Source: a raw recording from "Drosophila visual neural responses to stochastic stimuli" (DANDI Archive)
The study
The authors image neurons of the motion-detection circuit in the optic lobe of living fruit flies by two-photon microscopy during visual stimulation. They alter ion channel expression in single cell types to ask how the timing of excitatory and inhibitory inputs affects the speed tuning of motion detection.

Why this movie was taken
It is one of many recordings in the collection, not chosen for what it shows, and may be uneventful. It comes from a female control fly with no manipulation listed (CT1_GC6f); other flies carry RNAi against the calcium channel cacophony in CT1. The inhibitory amacrine cell CT1 expresses GCaMP6f (brighter when calcium rises; 930 nm excitation). One fluorescence panel, grey. The clip is the first minute (0 to 59.69 s; raw frames 1-780 of 11577), with 4 raw frames averaged per movie frame, about 0.31 s apart; this assumes 13 Hz, as the file also lists 3 Hz. Faster changes are blurred. Stimulus type and times are not stored; stripes or uniform flicker are probably stray stimulus light. The stored frames appear already motion-corrected, so jumps or black margins are possible; bleaching is not corrected. Contrast is fixed; scale and orientation are not recorded.

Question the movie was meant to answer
How does the calcium signal in CT1 behave over time, and in which parts of the field, during a visual stimulus session in a control fly?

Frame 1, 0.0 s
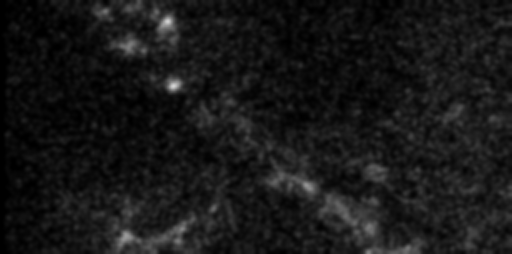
CT1 is a single giant amacrine cell in each optic lobe, and this field should contain a slice of its arbor. From other work, it is GABAergic and sends a terminal into nearly every column of medulla layer 10 and lobula layer 1, where it inhibits the dendrites of the motion detectors T4 (brightening edges) and T5 (darkening edges). Thin neurites isolate these terminals electrically, so each can follow local contrast almost as if it were a separate cell. Depolarization opens voltage-gated calcium channels such as cacophony, which drives GABA release. GCaMP6f reports the resulting calcium, and this control fly supplies the baseline timing against which cacophony knockdown is compared.

At the start, GCaMP6f signal is sparse and weak, concentrated in a broken diagonal band, a shorter strand converging toward it, and a clump of patches beside an isolated, compact bright spot. The bands are probably columnar terminals cut along a layer, but which is medulla and which lobula cannot be settled here. The bright spot could be a thick neurite in cross-section, a terminal, or a non-CT1 cell in the driver line. Brightness also depends on how much indicator lies in the focal plane, so one frame cannot distinguish active terminals from resting ones.

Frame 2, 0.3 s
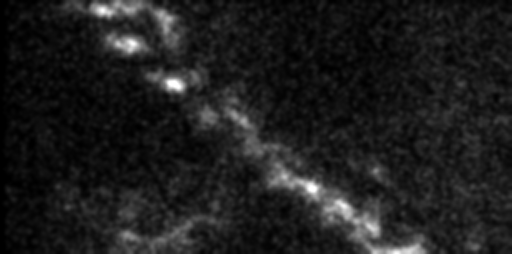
Calcium probably rises across many CT1 terminals together: within about 0.3 s GCaMP6f signal roughly doubles or more in every terminal along the diagonal band, filling its gaps, and in the patches at its far end. Depolarization opening voltage-gated calcium channels could do this at this speed, and a rise shared by the whole row suggests common drive, such as a full-field luminance change or the start of scanning, though nothing in the background light changes here.

The shorter strand does not join in: its total signal stays within about 10%, although its line looks less crisp. In other work, medulla CT1 terminals prefer brightening, while lobula terminals respond positively to darkening, and to brightening in the surround (PMC8371135). The two strands could therefore be these two layers under different drive; one interval cannot show that. The tissue hardly moves sideways, but a shift in depth remains a real alternative, because terminals brighten by different factors and the strand's outline changes.

The compact spot also brightens, gaining dimmer flanking signal in line with the band, making a terminal in the same layer likelier than a separate cell.

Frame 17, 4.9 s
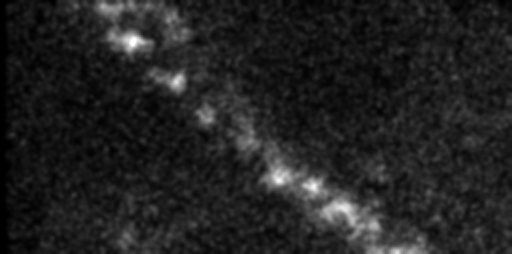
CT1's terminals hold an elevated GCaMP6f signal that sags by roughly a tenth, then rise together at 4.3 s, probably in answer to light. At that moment the background, including tissue-free areas, jumps by the same amount everywhere and stays up, as expected if the stimulus screen brightened. Signal along the band rises by about a fifth beyond that added light, within one 0.3 s frame, in the clump, the compact spot and the lower terminals. The margins do not move at this step, so shared depolarization admitting calcium in many columns explains it better than a change of focus, and its direction fits brightening-preferring medulla terminals. By 4.9 s the response is already declining, most clearly in the compact spot and the clump.

The shorter strand loses about half its signal over the first 2.5 s, brightens with the light at 4.3 to 4.6 s, and is fading again at 4.9 s. It therefore shares the response to brightening here, but not the sustained level of the band.

By 4.9 s the lower band resolves into separate clumps, probably neighbouring columnar terminals. Their altered outlines suggest some tissue movement too.

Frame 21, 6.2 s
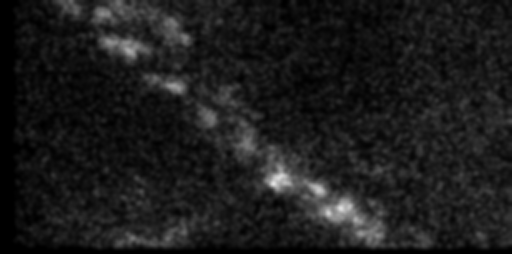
CT1's terminals lose the calcium they gained when the screen brightened, and the two strands part company when the light goes off. GCaMP6f along the band falls by about a sixth between 4.9 and 5.2 s, while the background is still bright, then stays low to 6.2 s, when the background drops. The early fall could be a response that fades under steady light, with calcium channels closing and calcium being cleared. Tissue movement contributes as well: the compact spot and the brightest neighbouring patch flatten and elongate, and widening black margins show the registration compensating for brain drift; it cannot restore terminals that leave the focal plane. Much of the lower band stays bright, so some divergence between columns is possible.

The shorter strand is weak through 5.8 s and then brightens by about half, beyond the background, at 6.2 s, just as the light falls and without a rise in the band. This happens although the lower margin is encroaching on it. Darkening could have driven calcium into this part of the arbor; one such step cannot yet exclude a change of focus.

The lower clumps remain recognisable throughout, supporting their reading as fixed columnar terminals.

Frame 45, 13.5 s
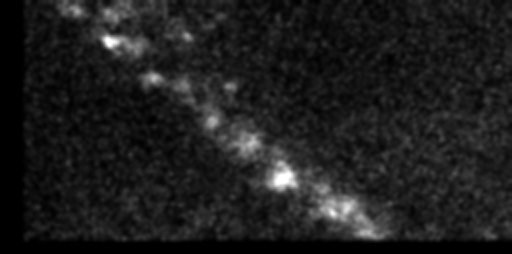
CT1's terminals answer a second and a third brightening of the screen, and from 12.6 s brain movement reorganises the pattern. The background is bright from 8.3 to 9.8 s and again from 12.3 s. Net of that light, GCaMP6f along the band rises by about a quarter within one or two frames of 8.3 s, wavers, and is lower in the dark at 10.5 to 12.0 s. It rises again from 12.3 s. The same terminals persist until then, and repeated rises at light onset favour calcium entry driven by brightening over chance drift. No sequence travels along the layer.

The shorter strand brightens briefly at both light onsets, 8.3 and 12.3 s, and also just after light offset, near 10.5 s, when the band is falling. Such responses at both transitions differ from the band's and suggest separate drive.

By 13.5 s one terminal in the lower band is the brightest and most compact, its neighbour nearly disappears, the upper patches brighten at their outer ends, and a small spot appears beside the band. The margins widen at the same time and outlines change along the whole band, so a new focal plane explains this redistribution best, on top of a real response to light. The lower margin now covers most of the strand's position.

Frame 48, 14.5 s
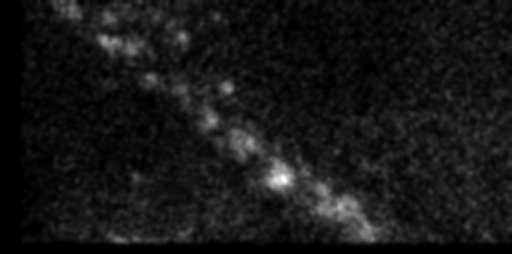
CT1's terminals probably lose calcium together as the screen darkens. GCaMP6f drifts down through 14.2 s, then falls by almost a fifth along nearly the whole band and in the upper patches at 14.5 s, beyond the loss of background light. The background starts to fall at 14.2 s and is fully dark at 14.5 s, so the terminals fall with the light. Reduced depolarization, with calcium channels closing and calcium being cleared, would cause a shared decline this fast, and falling at darkening after rising at brightening is what brightening-preferring medulla terminals should do.

The shorter strand does the opposite: it reappears at the lower edge at 14.5 s, and faint signal between it and the band rises slightly too. The same strand brightened at earlier light offsets, so a darkening-driven response is the better explanation. The lower margin retreats only a little in this interval and uncovers part of the strand, so returning focus may add to it.

The small spot beside the band keeps most of its signal. It appeared as the brain shifted, so it probably marks tissue newly in focus, not an opposite response.

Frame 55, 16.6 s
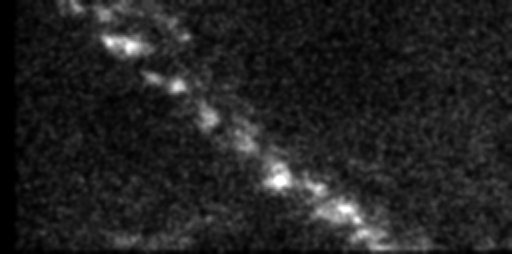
CT1's terminals gain calcium together as the screen brightens for the fourth time. GCaMP6f stays lower with small fluctuations through the dark until 16.0 s; the background starts to rise at 16.3 s, and at 16.6 s the upper patch, the pair of terminals below it, the brightest terminal and the lower clumps are brighter by about a quarter beyond the added light. The terminals keep their places during this step and the margins barely change, so a calcium rise explains it better than movement. A luminance step shared by all columns could depolarize every terminal and open voltage-gated calcium channels this quickly.

The shorter strand decays in the dark from its level after the last light offset, then gains modestly as the light returns. It stays faint and diffuse, so it joins in only weakly.

Earlier, the small spot beside the band fades by 15.1 s as the pair sharpens and the margins retreat, which fits its leaving focus.

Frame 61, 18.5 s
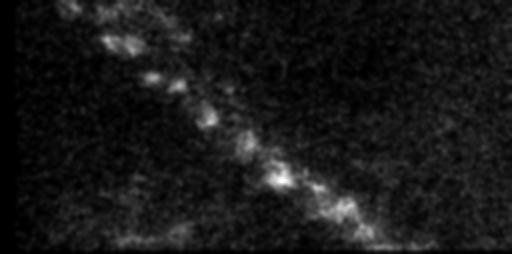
CT1's terminals show a brief peak at light onset, then a fluctuating raised level until the screen darkens. GCaMP6f drops back within about 0.3 s of the 16.6 s peak while the background stays bright, recovers partly by 17.8 to 18.2 s, mainly in the brightest terminal and lower clumps, and falls by about a seventh at 18.5 s as the light goes off. The terminals largely keep their places. A transient followed by a weaker sustained response is plausible for drive that adapts during steady light, although the swings within the bright period are not far above frame-to-frame flicker.

The shorter strand behaves differently: it declines through the bright period, then nearly doubles and sharpens at 18.5 s, when the band dims and the background darkens. Diffuse signal between it and the band appears in the same frame. The same opposition was present at 14.5 s, and the margins change little here, so darkening probably drives calcium into this part of the arbor. That fits the darkening-preferring lobula layer, although the strand also brightens at light onset and its layer cannot be identified from its shape.

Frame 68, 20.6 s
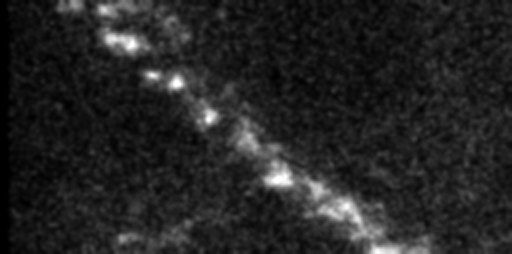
CT1's terminals gain calcium in two steps, one in the dark and one as the screen brightens. GCaMP6f in the small pair and the terminal below them is low at 19.1 to 19.4 s, recovers by 19.7 s, and is highest at 20.6 s, while the brightest lower terminal changes less. The first step comes before the background starts to rise at 20.3 s, so light does not explain it; the terminals become more compact as the margins retreat, and improving focus probably contributes. The second step, about an eighth beyond the added light, comes with the full background rise at 20.6 s and with steady margins, matching the earlier responses to brightening through shared depolarization and calcium entry. The terminal newly bright at the lower edge has simply been uncovered.

The shorter strand and the diffuse signal above it fade from 18.8 to 19.4 s, as expected for a response to the previous darkening that decays in under a second. The strand then begins to recover and is bright again at 20.6 s with the light. It therefore responds to both transitions, while the band rises only with brightening.

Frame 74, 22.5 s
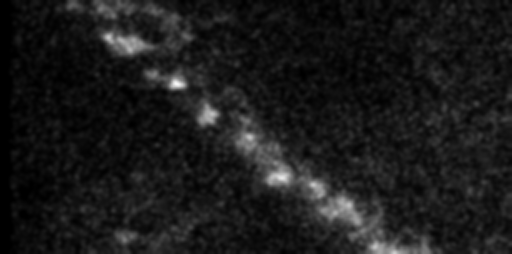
CT1's terminals lose about a fifth of their signal within 0.3 s of the 20.6 s peak, although the screen stays bright, then hold a fluctuating level. GCaMP6f falls in the upper pair, the terminal below them and the brightest lower terminal, recovers in part by 21.8 to 22.2 s, and slips by about an eighth at 22.5 s as the background darkens. The terminals stay in place and the margins hardly move, so a transient response to light onset is plausible, with calcium channels closing and calcium being cleared. Terminals also soften at 20.9 s, so a small axial shift could contribute. The last drop comes with the light offset and probably reflects loss of the shared drive.

The shorter strand decays with the band after onset, is faint in the later bright period, and shows a small bright patch at 22.5 s as the light goes off and the band dims. Diffuse signal above it rises in the same frame. This is the beginning of the offset response seen after earlier bright periods, so low calcium between transitions explains its faintness at least as well as poor focus.

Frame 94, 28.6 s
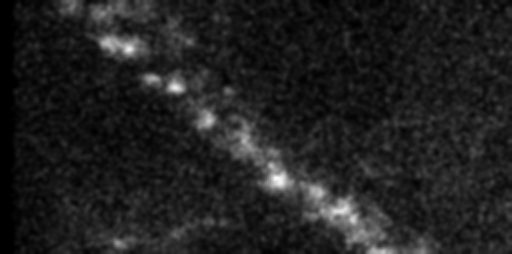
CT1's terminals rise with another bright period, from 24.6 to 26.2 s, between two dark ones. GCaMP6f is low at 22.8 to 24.3 s, then about a fifth higher at 24.6 s in the upper patch, the pair and the brightest lower terminal, and it stays high to 25.8 s before falling again. The terminals stay in nearly the same places and the gain exceeds the added background light, so shared depolarization reopening calcium channels is the likely cause.

Near 27.7 s, in the dark, one terminal of the pair becomes bright and compact while the upper patch dims. Electrically isolated terminals could diverge like this, but the pattern fades by 28.6 s and the image shifts slightly, so a focus change is as likely.

The shorter strand brightens at each light transition: just after offset at 22.8 s, at onset at 24.6 s, after offset at 26.8 s, and at the next onset at 28.6 s, fading in between. Diffuse signal above it rises mainly at the offsets. The strand is thus active at both brightening and darkening, which is neither simple opposition to the band nor chance defocus. Its thin, curved line at the onsets could be a neurite carrying small terminals, a guess.

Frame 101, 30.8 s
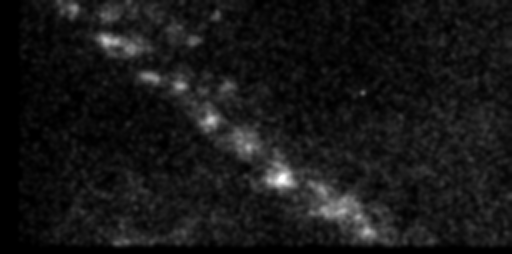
CT1's terminals probably respond to a last full bright period while the brain drifts back toward a position it held earlier. The background is bright from 28.6 to 30.2 s and dark at 30.8 s. GCaMP6f along the band is higher at 28.9 s and falls by about a sixth at 30.8 s as the light goes off, beyond the loss of background, so a shared decline in calcium is likely there.

Most of the redistribution comes from movement. The brightest lower terminal stays strong and compact to 30.5 s while the clumps below it fade, signal moves to the outer end of the upper patch and the outer member of the pair, and a small spot appears beside the band by 30.2 s. The 13.5 s frame had much the same arrangement, also with wide margins. Its return with the displacement strengthens the view that different parts of fixed terminals enter the focal plane, rather than particular columns opening calcium channels.

The shorter strand fades after the onset and is partly covered by the lower margin. Even so, it and the diffuse signal above it gain a little at 30.8 s, as they have at earlier light offsets.

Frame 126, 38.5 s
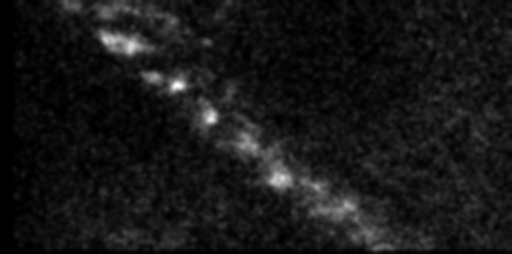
CT1's terminals settle to a steady level once the light pulses stop. After seven bright periods, each about 2 s long and about 4 s apart, the background stays dark and even for this whole interval, and GCaMP6f averaged over the band varies little until 36.6 s. The shorter strand and the diffuse signal above it also stay flat and low after a slow decay, with none of their earlier brief rises. Their quiet under constant light supports the view that luminance steps drove those rises, so low calcium is at least as likely as poor focus.

From 30.8 to 36.0 s signal strengthens in the upper patch and in the inner member of the pair, while the previously dominant lower terminal becomes less prominent. The margins retreat over the same period and outlines shift, so a changing focal plane could produce this without column-specific calcium entry.

At 37.2 s the upper patch, the pair and the terminals below them dim together, by about a tenth to a fifth, then recover by 38.5 s. The background does not change, so lost stray light is a poor explanation. A brief fall in shared depolarization is plausible, but the terminals also soften, leaving defocus possible.

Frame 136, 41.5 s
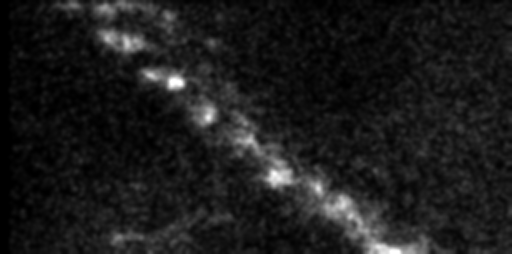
CT1's terminals probably gain calcium together without any change in background light. GCaMP6f dips at 39.4 s, recovers by 39.7 s, and from 40.3 s stands about a third above its level before the dip along the band, including the upper patch, the pair and the lower terminals. It stays high for about a second and eases by 41.5 s. The terminals keep their order and spacing, so shared depolarization opening calcium channels is plausible; a stimulus that changes the scene without much total light could supply it, but its content is unknown. The terminals also blur at the dip and sharpen during recovery as the brain drifts and the lower margin clears, so better focus probably contributes. The terminal at the lower edge brightens by 40.0 s partly because drift brings it into the field.

At 41.5 s the upper patch dims while the brighter member of the pair stays strong, a divergence seen in only one frame.

The shorter strand climbs steadily from 40.6 s, gaining roughly half by 41.5 s, when it shows as a thin, curved, possibly branching line. A gradual rise over four frames, at a place that responded to light steps earlier, suggests growing calcium at least as much as a shift in focus.

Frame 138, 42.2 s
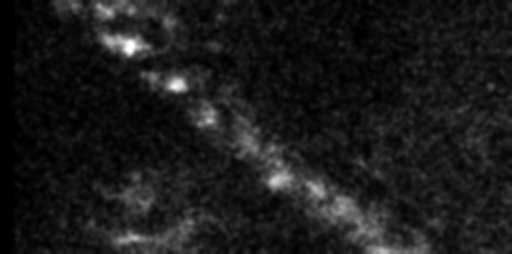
CT1's arbor probably responds here in the pattern it showed at light offsets: signal falls in the band while the shorter strand and the tissue above it brighten. GCaMP6f in the strand rises by about half over 0.6 s, and a diffuse, branched patch between strand and band rises about two and a half-fold, visible at 41.8 s and strongest at 42.2 s. The band meanwhile drops by about a fifth, most clearly in the lower terminals and the fainter member of the pair. The same patch and strand rose together at earlier darkenings, more weakly, so a darkening in their part of the visual field could admit calcium here. The background shows no such step, so the change would have to be local or carry little total light, which is a guess.

A shift in focus remains possible. The lower clumps soften, the side margin widens slightly, and the upper patch becomes stronger and more compact, reversing its dip at 41.5 s, so the band is not changing uniformly. It would be a coincidence, however, for defocus to uncover the very structures that answered light offset. Patch and strand may belong to another layer of CT1, perhaps lobula, or to one branching neurite with small terminals.

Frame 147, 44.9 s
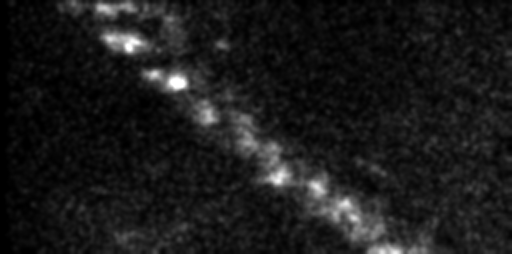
The raised calcium in CT1's strand and branched patch decays here, at different rates. GCaMP6f in the patch is back near its low level by 43.1 s, less than a second after its peak, while the strand persists as a thin, continuous line to 43.7 s and reaches its low level near 44.3 s. Calcium being cleared after a brief shared drive, faster in some branches than in others, would give this order; parts of an arbor leaving focus at different depths could as well.

The brighter member of the pair regains signal by 42.5 s and keeps it to 44.9 s, with the upper patch changing little at that step. Renewed calcium entry in that column is possible. Its fainter partner only gradually becomes more compact, which suits a slow change of focus.

The lower terminals fluctuate, soften by 44.3 s, then brighten into distinct clumps at 44.9 s, when signal along the band rises by about a fifth. The background is steady, so a shared calcium rise is plausible, but the side margin narrows and sharper focus probably contributes. The strand and patch take no part in this rise.

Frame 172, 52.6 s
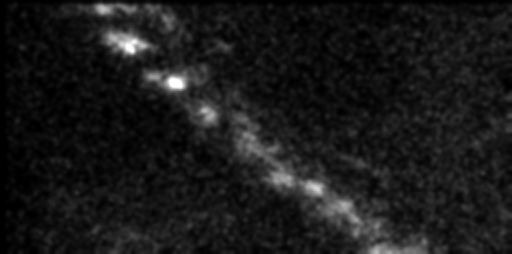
CT1's terminals diverge along the band: the lower ones settle to weaker, fluctuating GCaMP6f signal while the upper patch and the brighter member of the pair stay strong. The rise at 44.9 s lasts about 0.6 s, and the lower clumps drop by 46.2 s. One of them partly recovers at 47.4 s, and the group is then dim and diffuse from 48.6 to 51.4 s before that same terminal and its neighbours brighten modestly at 52.6 s.

The steady upper patch argues against bleaching as the cause. Less calcium entry in the lower columns alone is possible, since CT1's terminals are electrically isolated. However, the lower clumps also change outline and soften while the upper ones stay compact, so a slight tilt or depth change of the tissue is at least as likely, even though the margins move only a little. The brighter member of the pair is close to display white, which could hide small changes shared with the rest.

The shorter strand and the patch above it stay flat and low throughout, while the background is constant too. They flared with the light steps, so their quiet here suggests that no comparable luminance change is reaching that part of the arbor, though poor focus cannot be excluded.

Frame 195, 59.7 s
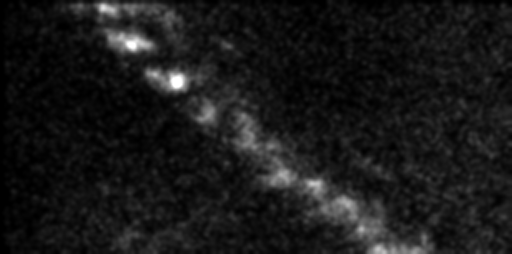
CT1's arbor repeats the sequence seen near 41 to 42 s: a shared rise in the band, then a flare in the branched patch and the strand. At 53.8 s GCaMP6f is about a quarter higher along most of the lower band, in the terminal above it and in the dimmer member of the pair. As the band falls back, the diffuse patch rises to about four times its resting signal at 54.5 s, for little more than half a second, and the strand peaks with it at 54.2 to 54.5 s. The earlier flare had the same location and order, 12.3 s before, and light offsets gave a weaker version of it. A shared visual drive with brightening and then darkening components would explain this; the background shows no step of light, so the stimulus is a guess.

The margins barely move and the terminals keep their order, so movement is a weaker explanation, although the lower clumps sharpen at the peak and better focus may contribute. The brighter member of the pair is close to display white, which could hide small changes.

The band declines through 55.1 s to a low at 56.0 to 56.9 s and then partly recovers. The strand and patch return to rest by 56.0 s and stay there to the end of the minute.

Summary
CT1 is one giant GABAergic amacrine cell with a terminal in each column of medulla layer 10 and lobula layer 1 (PMC6338461). From other work, its electrically isolated terminals inhibit T4 and T5 dendrites column by column, with voltage-gated calcium channels driving release. Here a diagonal row of clumps, probably columnar terminals, brightened within 0.3 s of the sparse opening frame and then held a maintained, fluctuating GCaMP6f signal.

From 4.3 to 30.5 s the background shows seven bright periods of about 2 s, about 4 s apart, probably stray light from a screen that brightens and darkens. The terminals rose by about a fifth on average at light onset, beyond the added light, and fell at most offsets. The shorter strand brightened briefly at both onset and offset, and a diffuse patch above it brightened mainly at offset. After 30.8 s the background was steady. Shared rises in the band followed at 40.3 to 41.5, 44.9 and 53.8 s. The first and last were each followed within about two seconds by a flare in the patch and strand, at 42.2 and 54.5 s. Brain movement rearranged the pattern near 13.5 s and again by 30.5 s, so single-terminal changes are hard to assign to calcium entry.

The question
The movie answers this in part. The signal lies mainly along the diagonal row, which responds to brightening with a modest rise, often peaking in the first frames, as expected for medulla terminals. The strand and patch respond at a different phase: the strand to both transitions, the patch to darkening. That fits a differently driven layer, perhaps lobula, where CT1 responds positively to darkening bars and, in the surround, to brightening ones (PMC8371135), but the anatomy here does not prove it. No sequence travels along the row. The stimulus is inferred from background light only; its content after 30.8 s is unknown, and without a focus control, tuning cannot be judged. Averaging blurs latencies below 0.3 s. Comparing 22.5, 41.5 and 59.7 s shows the same terminals persisting in order.

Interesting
1. The strand and patch flare at 42.2 and 54.5 s, 12.3 s apart, in the same place and just after a rise in the band. I think a visual response is likely, because weaker flares follow light offset; a repeated shift in depth is possible. Repeating the stimulus with its timing recorded, and a calcium-insensitive red marker for focus, would test this.

2. The strand answers both brightening and darkening. It could be lobula terminals with mixed center and surround input, or a neurite passing signals from both layers. I am fairly confident of the two-phase response, not of the identity. A z-stack with sparse labelling, and local ON and OFF flashes, would separate these.

3. Lower terminals weaken from 46 to 52 s while upper ones stay bright. This could be independent calcium in isolated columns; confidence is low, because the lower clumps also soften and near-saturation may hide upper changes. Fast volumetric imaging with a structural marker and local stimuli would separate the two.

